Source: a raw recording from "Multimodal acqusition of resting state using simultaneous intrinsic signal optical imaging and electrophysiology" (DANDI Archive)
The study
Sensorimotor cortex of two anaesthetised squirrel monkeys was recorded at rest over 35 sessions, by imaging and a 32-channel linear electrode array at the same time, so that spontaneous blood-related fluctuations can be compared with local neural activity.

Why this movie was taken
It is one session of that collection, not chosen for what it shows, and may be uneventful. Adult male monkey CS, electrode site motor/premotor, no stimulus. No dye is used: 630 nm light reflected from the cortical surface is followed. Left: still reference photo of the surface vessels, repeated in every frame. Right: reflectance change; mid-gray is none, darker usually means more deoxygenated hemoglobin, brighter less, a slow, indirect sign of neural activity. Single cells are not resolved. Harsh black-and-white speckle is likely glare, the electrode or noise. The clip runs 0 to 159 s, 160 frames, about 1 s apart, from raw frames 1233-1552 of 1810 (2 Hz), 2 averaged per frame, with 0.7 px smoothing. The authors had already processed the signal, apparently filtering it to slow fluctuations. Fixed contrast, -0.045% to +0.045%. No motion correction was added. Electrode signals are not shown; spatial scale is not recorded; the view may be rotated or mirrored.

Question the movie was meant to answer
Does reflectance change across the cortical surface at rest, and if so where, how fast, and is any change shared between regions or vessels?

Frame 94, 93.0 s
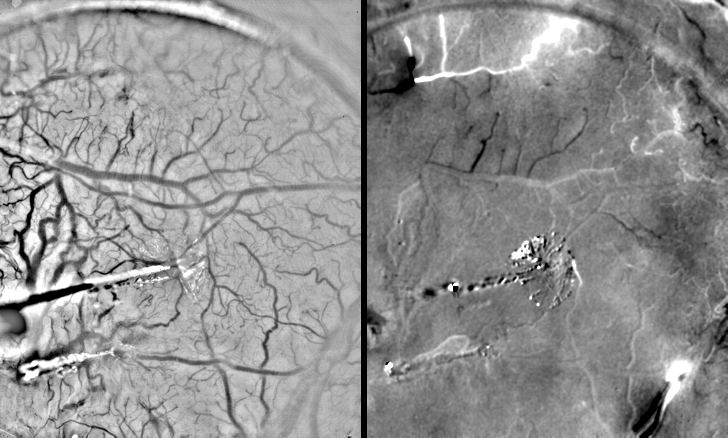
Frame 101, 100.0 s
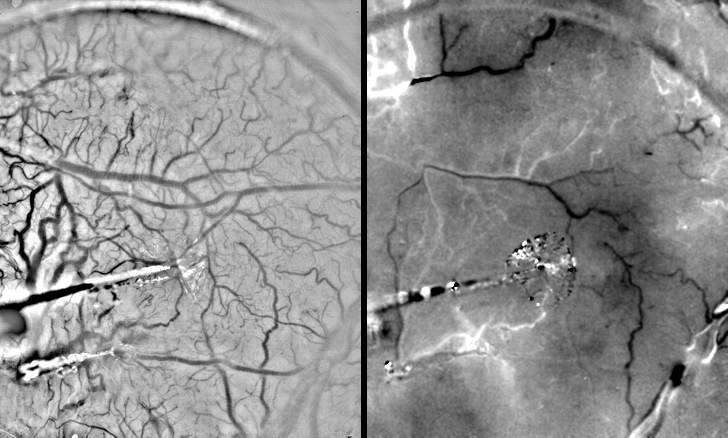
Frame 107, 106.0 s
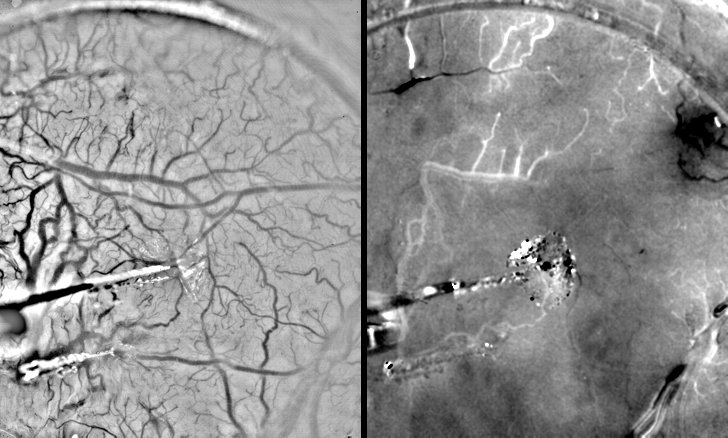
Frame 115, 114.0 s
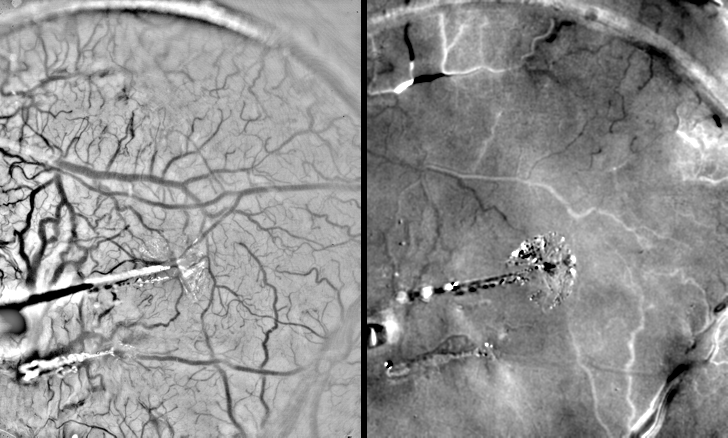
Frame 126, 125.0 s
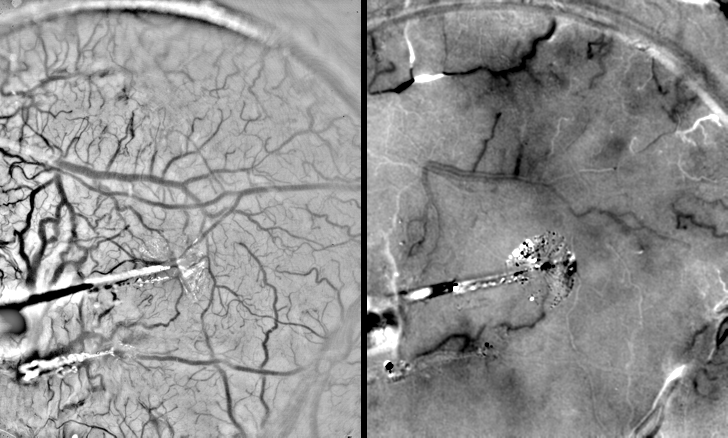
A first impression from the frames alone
Two vessel systems leading apart from one territory change sign together. Seen: at 99-100 s the upstream trunk, its feeders and a long branching vessel beyond the electrode are all dark. At 113-118 s they are all bright, with brighter tissue between them at 118 s. The two systems lead away in different directions. Inference: blood carried along a single vein cannot explain this joint change, so it is better evidence for a shared tissue or arteriolar event in a venous watershed than any change that runs along a vein. The match is not constant: the long vessels are dark at 131-136 s while the trunk is partly bright at 133 s. Average removal could add some shared or opposed signal. The territory is close to the electrode, so this is where a neural link is most testable.

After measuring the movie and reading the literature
Two diverging brain veins brighten and darken together
In one resting, anaesthetised monkey, two surface vessels that start about 24 pixels apart and run off in different directions darkened and brightened together with the cortex between them at 8 of 8 large swings, a match that repeated clearly in one of three other sessions and whose cause is unknown.

What this movie cannot test comes first: with no angiogram, electrode trace or second wavelength, neither the vessels' identity nor the cause of the change is established.

Two surface vessels lead away from one region of cortex. One is the right arm of a trunk that runs left; the other starts about 24 pixels away and runs to the lower-right sinus, with no visible join. They look like veins: side-by-side bright and dark streams run down the trunk, and the parallel presumed artery barely changes.

The reader's event is real. Both vessels are darkest near 101 s and brightest near 117-118 s, within about a second of each other and of the tissue between. It is not a one-off: whole-clip correlation is 0.83, and 0.71 outside the event. Both share the tissue's sign at 8 of 8 large swings.

That count is weaker than it looks, since 24% of moved copies of this geometry do as well. Strength is rarer: 0.5% of moved shapes and 1.5% of vessel pairs at similar distance. About five pairs in the field are as strong, and this one was chosen by eye. The trunk further left is not shared, and the lower long vessel joins only in this cycle.

Three other sessions of this monkey show the same vessels. The full pattern repeats clearly in one of three; in another the vessels largely ignore the tissue (2 of 7 swings), and in the third the match is no better than background. Together 23 of 29 swings agree. Monkey W was not tested.

Could processing have made it? The frame mean is nearly constant, so the spatial mean was probably removed; this makes opposite signs elsewhere uninterpretable. Removing the median, remote tissue mean or three remote components still leaves 0.83, 0.72 and 0.79 here, though less in the repeats. Slow filtering reduces independent events, which the phase-randomised test allows for. Two-frame averaging hides sub-second delays; 0.7-pixel smoothing cannot bridge 24 pixels. The excerpt is under a fifth of the recording, so how often this happens is unknown.

A shared tissue change reaching two drainage systems remains the best explanation (about 65%). Removing the tissue signal here drops the correlation to 0.19, as predicted; in the repeats it stays 0.43-0.66, which is against it being the whole story. Carriage along one vein is unlikely, so that part of the reader's inference holds; arteriolar or neural origin is untested.

The record does not mention this. The nearest paper opened, PMC6099526, already shows local slow oscillations with attached vessels. New here is only the diverging pair, in one animal.

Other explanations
(1) Ordinary spatial smoothness, with an eye-picked pair: about 22%. For: tissue 40-80 px apart averages r 0.3-0.5; 8/8 agreement is matched by 24% of moved shapes; 1.5% of vessel pairs are as correlated; rec_16217850 does not beat its null (29%). Against: 0.5% and 0.9% moved-shape nulls in two movies, and local vessel contrast also agrees. It overlaps the best explanation, since a smooth tissue patch is one source of smoothness.
(2) One continuous vessel or an unseen join: about 7%. For: heads only 23.5 px apart; sharing beyond T in three movies fits a hidden link. Against: no visible join and no delay across the gap in the flagged event; 1 s sampling would miss a shorter delay.
(3) Mean removal, filtering or display: about 4%. See full report; a check argues against it for the same-sign result.
(4) Shared feeding-artery or arteriole dilation: a cause within the best explanation, not excluded.

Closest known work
Nearest: PMC6099526 (opened passages): slow oxy/deoxy oscillations in exposed human cortex, confined to local, sometimes overlapping regions, with small vessels taking part in only one. Same: local patches and attached vessels share a slow rhythm at rest. Left as new: a pair of diverging vessels sharing the change with the tissue between their heads, in one monkey.
PMC7741035 (opened passages): stimulus-evoked tissue deoxyhaemoglobin change followed by pial veins. Same: veins inherit tissue change. Differs: evoked; no two-basin test.
PMC12272202 (opened passages): large vessels correlate with each other and with grey matter in resting human fMRI. Differs: coarse; attributed mainly to physiological noise.
PMC11931294 (opened passages): vein and tissue compartments in awake mice during locomotion; no such boundary event in passages read.
PMC12320002, PMC10406257: abstracts only.

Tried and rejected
Steady downstream transit: distal dark troughs in the long vessel lag 1-3 s but its distal bright peak comes 2-3 s early. T's signal as one stream down the trunk: only a narrow stripe keeps r about 0.1. Sign agreement as evidence: not distinctive. Full mediation by T: holds here (partial r 0.19), not in the repeats (0.62, 0.66, 0.43). Removing three remote-tissue components lowers A-B to 0.79 here, 0.46, 0.56 and 0.31 in the repeats. First registrations failed (NCC 0.21, 0.14) and were redone; SIFT was unavailable.

